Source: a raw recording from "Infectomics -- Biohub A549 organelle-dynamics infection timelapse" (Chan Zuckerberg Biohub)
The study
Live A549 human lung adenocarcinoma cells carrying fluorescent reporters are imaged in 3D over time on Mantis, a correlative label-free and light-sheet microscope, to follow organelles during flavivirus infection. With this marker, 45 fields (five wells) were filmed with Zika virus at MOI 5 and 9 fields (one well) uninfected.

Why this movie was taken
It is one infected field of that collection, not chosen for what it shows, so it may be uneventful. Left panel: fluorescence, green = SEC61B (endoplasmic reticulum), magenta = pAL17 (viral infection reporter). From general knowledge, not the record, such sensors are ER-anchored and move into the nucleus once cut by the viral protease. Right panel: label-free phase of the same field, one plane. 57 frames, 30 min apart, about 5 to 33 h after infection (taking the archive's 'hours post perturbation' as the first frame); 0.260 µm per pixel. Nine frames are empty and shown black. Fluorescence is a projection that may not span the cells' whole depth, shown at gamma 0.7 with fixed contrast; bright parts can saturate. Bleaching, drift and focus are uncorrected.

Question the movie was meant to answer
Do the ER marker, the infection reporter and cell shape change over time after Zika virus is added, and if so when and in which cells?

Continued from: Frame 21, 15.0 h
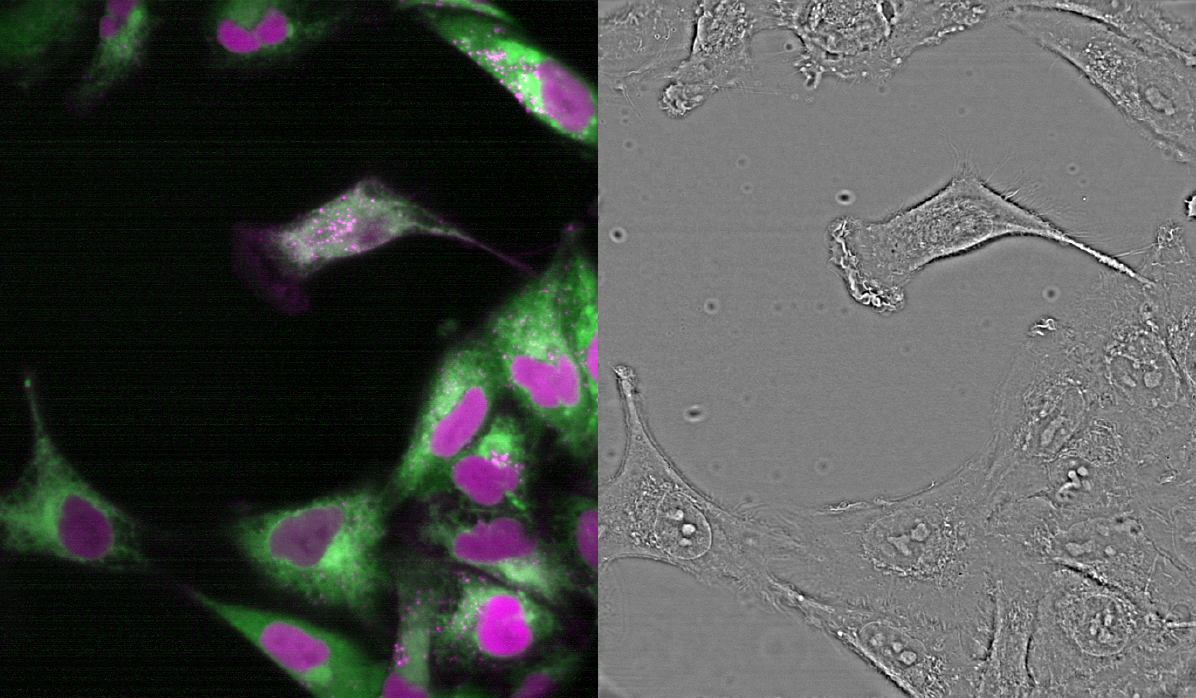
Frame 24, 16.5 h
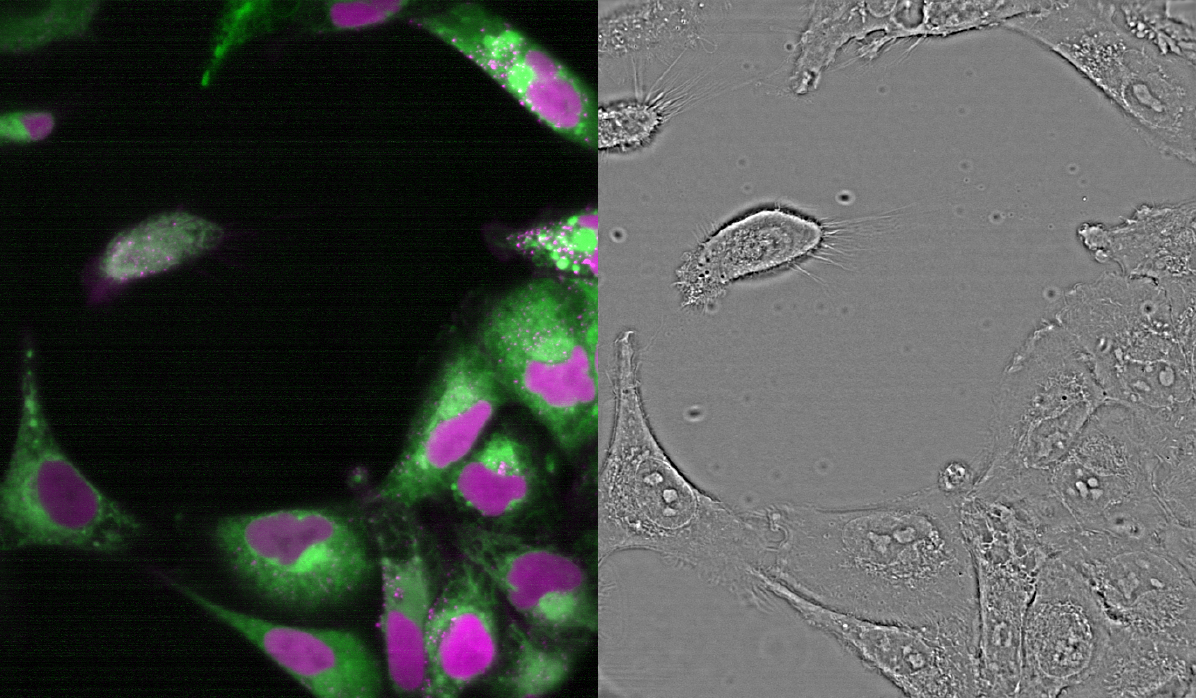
The upper-right cell shows the clearest combination of infection signs so far. Its SEC61B bodies, already distinct at 15.0 h, become compact globules by 16.0 to 16.5 h, one pressing a notch into the nucleus, while its nuclear pAL17 reaches about twice its 11.5 h level. A cell arriving at the right edge carries similar SEC61B globules among pAL17 puncta. Growing clusters of this kind are how Zika concentrates ER in other work (PMC10754076). Reporter expression alone is an unlikely cause, because uninfected cells with equally strong SEC61B do not build them, but stress-induced ER whorls, which also contain the Sec61 complex (PMC8026990), could look alike and could themselves follow infection.

The gap-edge cell's nucleus folds around its SEC61B mass while its pAL17 remains weak, though slowly increasing, so this deformation may be mechanical. Deeper in the group, the compact bright-nucleus cell elongates again, which argues against mitotic rounding.

The migrating cell frees its tail by 15.5 h, puts out two ruffles at 16.0 h, then contracts into a compact body trailing retraction fibres. The small upper-left cell detaches, blebs at 16.0 h and moves toward the field edge, probably through similar contractile cycles.

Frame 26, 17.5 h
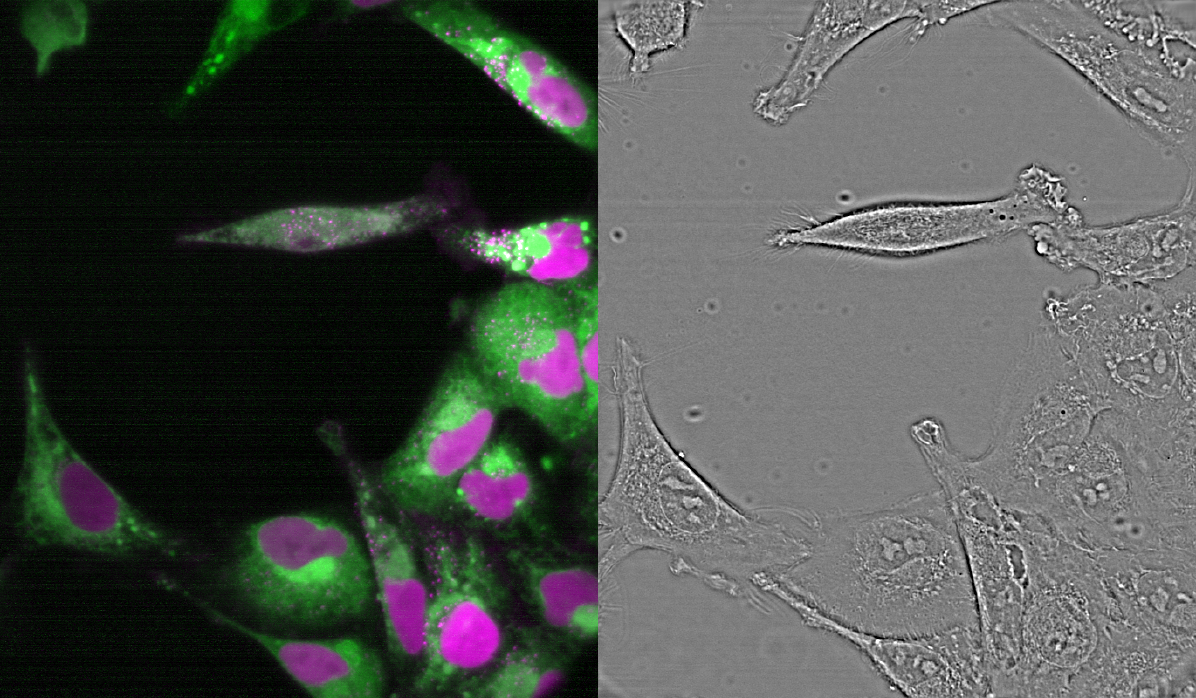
The right-edge cell now also shows both changes expected of infection. As it moves into view, its nucleus has very strong pAL17, and the largest of its SEC61B globules presses into that nucleus. In the upper-right cell the globules persist too, leaving a small pAL17-positive nuclear lobe beside the main body, and nuclear reporter is more than double its 11.5 h level. Globules lasting this long are unlikely to be passing ER crowding. The right-edge cell's onset was off-field, but the upper-right cell's rise was followed within view, so its two changes can be ordered: reporter entry was under way before the globules formed. The gap-edge cell keeps its SEC61B crescent against a weaker nucleus whose pAL17 has crept upward since 13.0 h, so ER gathering and reporter cleavage need not keep pace.

The migrating cell reverses polarity: by 17.0 h its ruffle forms on the side that had trailed retraction fibres, and by 17.5 h the cell is a spindle whose front meets the right-edge cell. Its nucleus stays dim. In the lower group, a slender cell pushes a blunt, SEC61B-poor process into the gap by 17.0 h.

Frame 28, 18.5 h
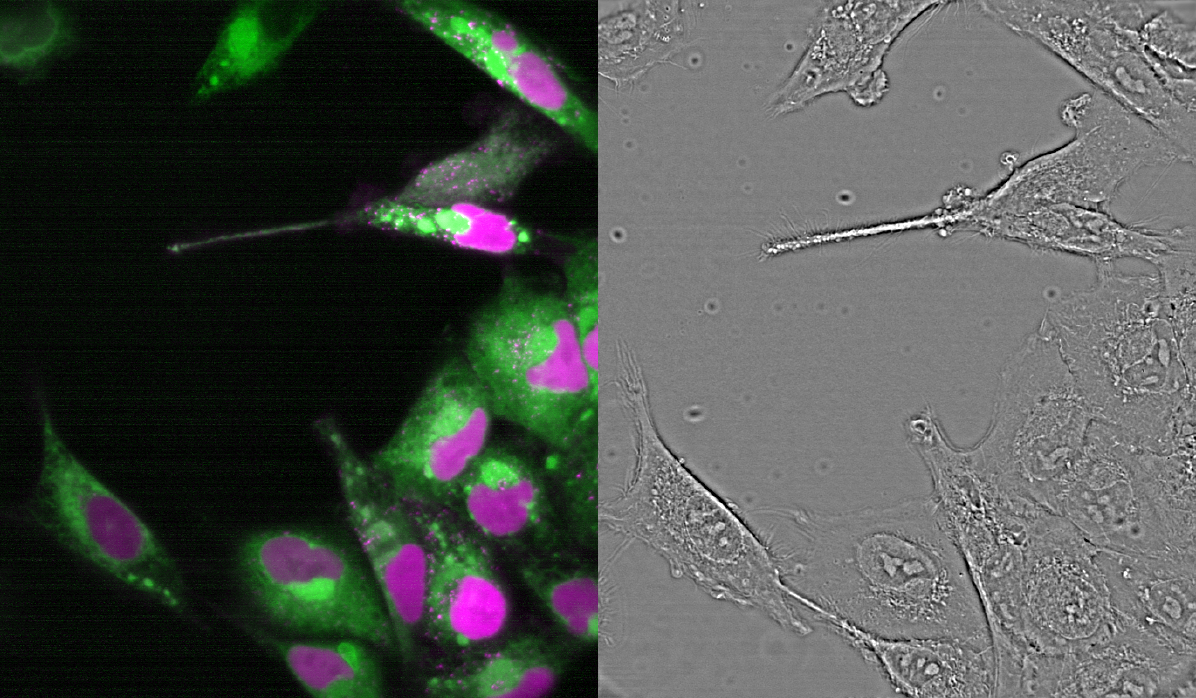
The migrating cell pulls its body between the upper-right and right-edge cells but has not freed its rear. Its front broadens by 18.0 h, then its body flattens and advances while the old tail tip stays put, drawing the spindle into a long, thin tether by 18.5 h. Adhesion at that tip is probably resisting contractility. SEC61B persists faintly along the tether, so some ER probably remains in it. The cell still lacks a bright nuclear pAL17 signal.

The right-edge cell remains a strong infection candidate. As it elongates alongside the migrating cell, its SEC61B globules resolve into distinct bodies and the largest still indents the strongly pAL17-positive nucleus. They move with the cell and survive its shape change, so they are stable ER bodies rather than passing crowding. Uninfected cells do not build such bodies, which favours viral remodelling or an ER stress response to infection over an effect of the marker alone. The upper-right cell likewise keeps its globules and nuclear lobe. A top cell shows a dense SEC61B mass with almost no pAL17, so its infection state cannot be read.

The small upper-left cell re-spreads, showing its rounded state was reversible.

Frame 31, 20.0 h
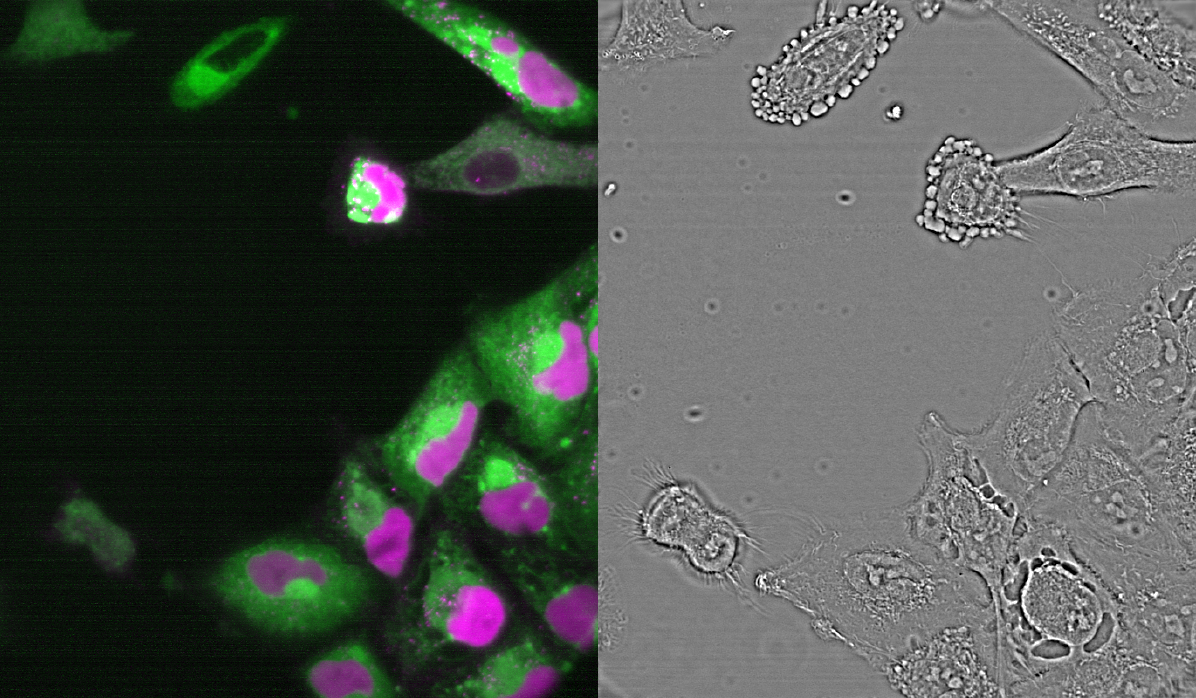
The right-edge infection candidate contracts between 19.0 and 20.0 h from a spindle into a compact, bleb-covered cell. Its strongly pAL17-positive nucleus becomes lobed around the SEC61B globules, which persist. Early death and strong actomyosin contraction both fit, since neighbours have recovered from blebbing, and compaction alone could brighten both markers. The top cell also blebs from 19.0 h yet stays elongated with no nuclear pAL17, so blebbing does not track the reporter. The migrating cell has freed its tether by 19.0 h and its nucleus stays dim.

The lower-left cell divides. It is still spread with a pAL17-filled nucleus at 19.0 h, then shortens onto retraction fibres and loses that signal by 19.5 h, consistent with envelope breakdown; by 20.0 h a furrow pinches it into two lobes.

In the lower group, clear spaces open around the bright-nucleus cell from 19.5 h. They may be gaps as it contracts from its neighbours, or vacuoles like those Zika induces in other cells. Its retained nuclear pAL17 argues against mitosis.

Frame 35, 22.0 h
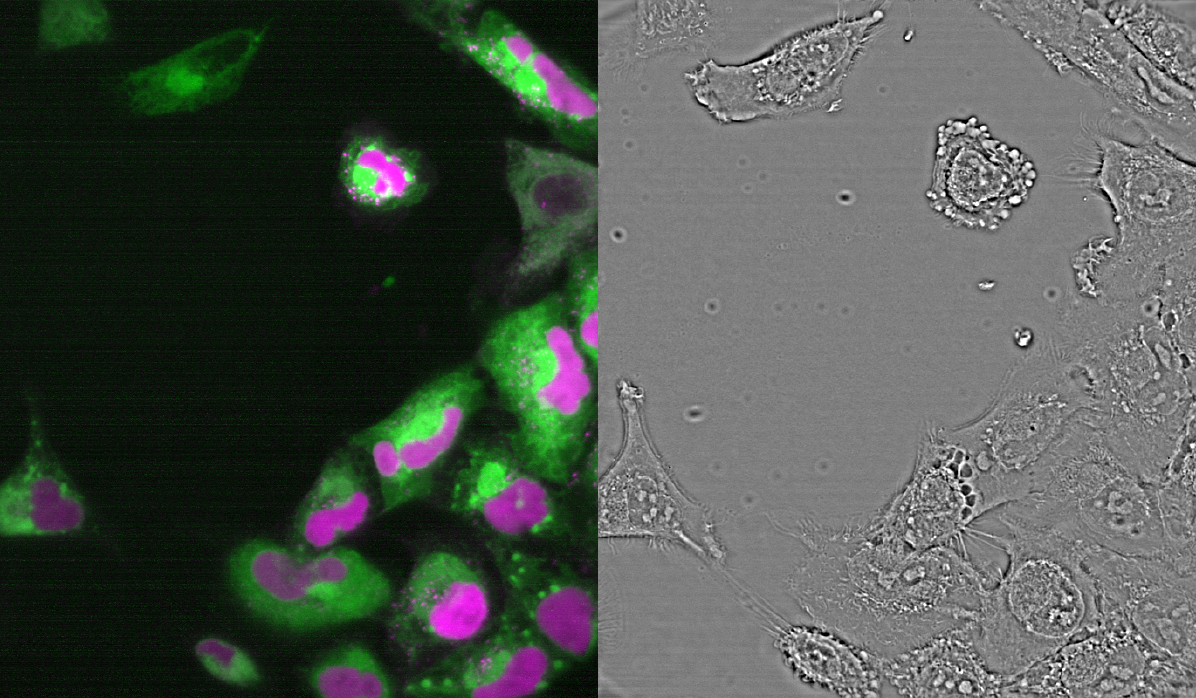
The lower-left cell completes chromosome segregation and most of cytokinesis. Its daughters are joined by a narrow bridge at 20.5 h, regain nuclear pAL17 by 21.0 h, and crawl apart, drawing the link into a very thin strand by 22.0 h. Final abscission is not resolved, and reporter return again probably reflects re-import.

In the gap-edge cluster, one nucleus beside a persistent SEC61B-rich mass grows a bud from 20.5 h. By 22.0 h only a narrow pAL17-positive neck, if any, joins this round lobe to the main body. The cell is not dividing, so ER pressure or cytoskeletal squeezing probably deforms the envelope. A spread neighbour's nucleus also becomes two-lobed, but neither nucleus clearly brightens.

The clear spaces around the bright-nucleus cell close by 21.0 h, favouring intercellular gaps over vacuoles. The top cell stops blebbing and spreads a ruffled front by 22.0 h. The infection candidate stays blebbed with a lobed nucleus, separating from the migrating cell; retained nuclear pAL17 gives no sign of envelope rupture, so death is unproven.

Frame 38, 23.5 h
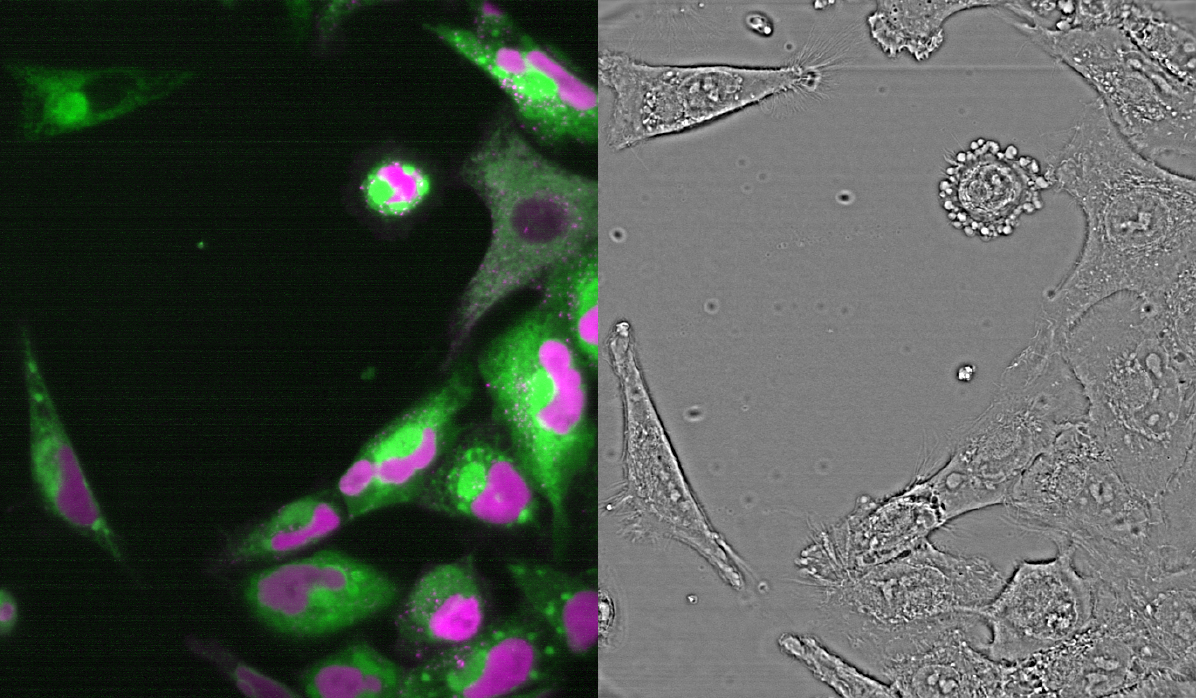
Several gap-edge cells now keep a compact SEC61B mass in a curved, pAL17-positive nucleus. In the large right-hand one, the mass becomes more sharply defined in the nuclear hollow by 23.5 h. Its nuclear pAL17, more than twice the 8.5 h level, has levelled off since about 17.5 h, so reporter entry came first and ER compaction continues after it. In A549 cells, Zika replication vesicles also gather on one side of the nucleus (PMC13288479), and uninfected cells keep no such masses, so shared infection is likely. The formerly migrating cell contrasts with them: it spreads out, keeps an even ER mesh without a mass, and has a dim nucleus. The budded nucleus stays joined by a pAL17-positive neck, so the bud has not become a separate micronucleus.

The right-edge candidate contracts from an irregular outline at 22.0 h to a nearly round, bleb-ringed cell. Large SEC61B bodies squeeze its nucleus, but retained nuclear pAL17 shows no sign of envelope rupture, so contraction fits as well as dying.

The lower-left daughters crawl apart, and by 23.0 h no strand joins them, suggesting that abscission is complete.

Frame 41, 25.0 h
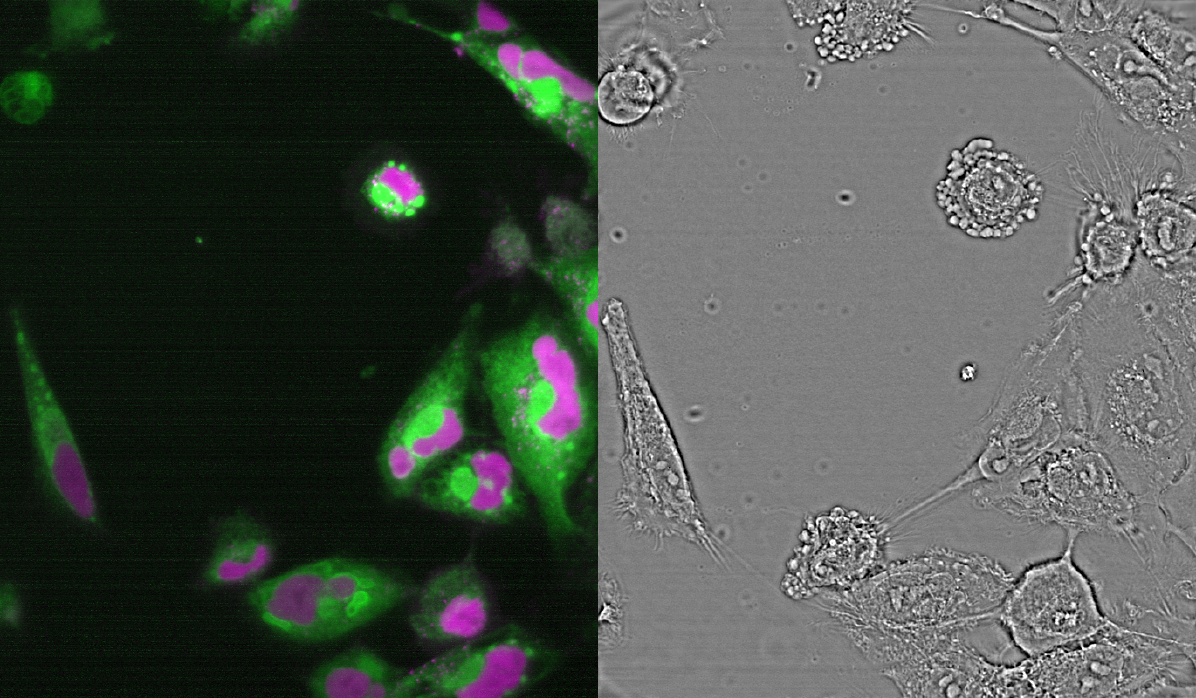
The formerly migrating cell divides. It is still spread at 24.0 h. By 24.5 h its dim nucleus has lost its clear outline, and SEC61B and pAL17 puncta reach into the nuclear area, as envelope breakdown would allow. By 25.0 h two compact daughters lie side by side among retraction fibres. An even ER, a dim nucleus and rapid division suggest little or no infection.

The gap-edge cells instead deform further without dividing. The nucleus between the budded and large right-hand cells becomes deeply lobed around an SEC61B-containing hollow. In the lower group, a moderately labelled nucleus carries a round lobe beside new, bright SEC61B loops. ER remodelling is spreading, though nuclear pAL17 does not clearly rise further. The gap-edge leader rounds and blebs, still tethered.

The pAL17-poor top cell rounds and blebs by 24.0 h, then swells into a smooth sphere and loses its dense SEC61B mass by 25.0 h. Ballooning probably marks failing membrane integrity and death, but the cause is unreadable without reporter. The right-edge infection candidate behaves differently: at 24.5 h it loses many of its blebs and spreads a thin skirt with ER mesh in it, then contracts and blebs again by 25.0 h with nuclear pAL17 intact. It can still build protrusions, which argues against committed death.

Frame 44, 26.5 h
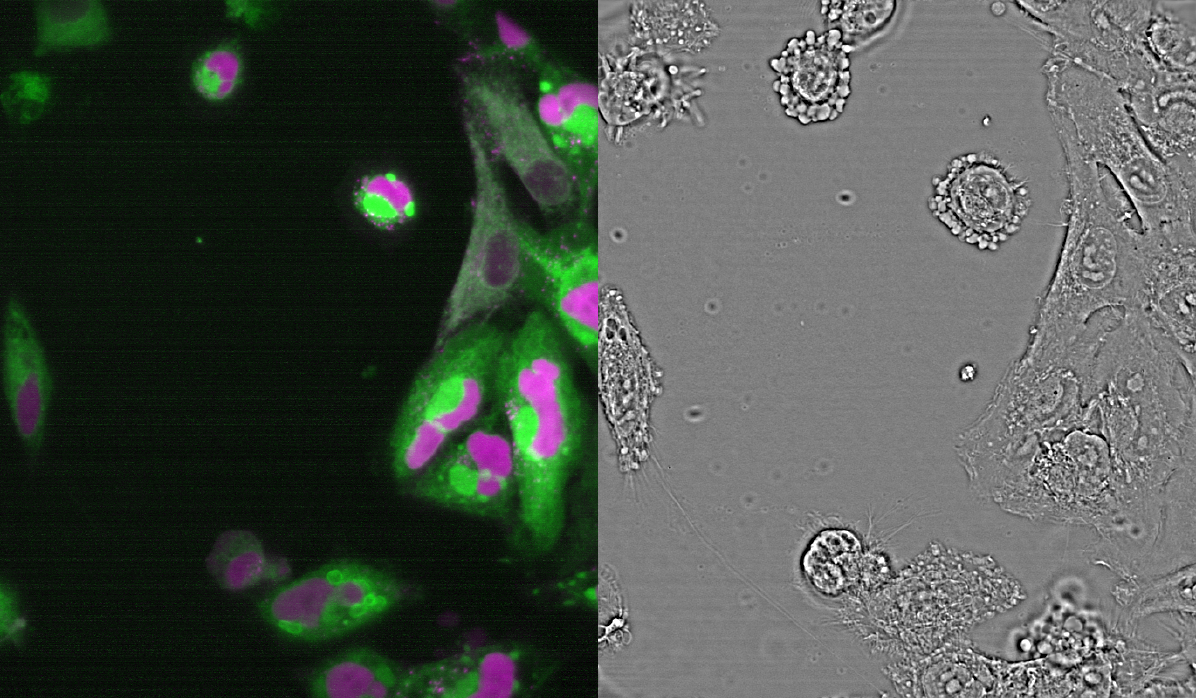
Two reporter-positive cells now lose integrity, one in stages and one abruptly. The gap-edge leader stops blebbing and swells into a smooth sphere by 26.0 h; by 26.5 h it is vacuolated, its SEC61B has faded, and weaker pAL17 spreads beyond the nucleus. In the lower group, the rounded bright-nucleus cell keeps nuclear pAL17 through 26.0 h, though below its earlier peak, then breaks into blebs and loses nearly all signal by 26.5 h. Failing nuclear and plasma membranes probably let the reporter escape. The second cell's nuclear pAL17 roughly doubled between 11.5 and 20 h, so it was probably infected, and viral killing is plausible; the cause of death is not imaged in either.

The two recent daughters flatten by 25.5 h and re-form dim nuclei and even ER, strengthening their role as healthy, low-infection comparisons. The lower-group cell with SEC61B loops gains more rings around its lobed nucleus, while the gap-edge masses persist.

Another cell with a bright nucleus and SEC61B mass contracts into a bleb-ringed body, resembling the still-intact right-edge candidate. The ballooned upper-left cell becomes spiky and granular as its remaining SEC61B shrinks into a clump, which fits a dying cell rather than a recovering one.

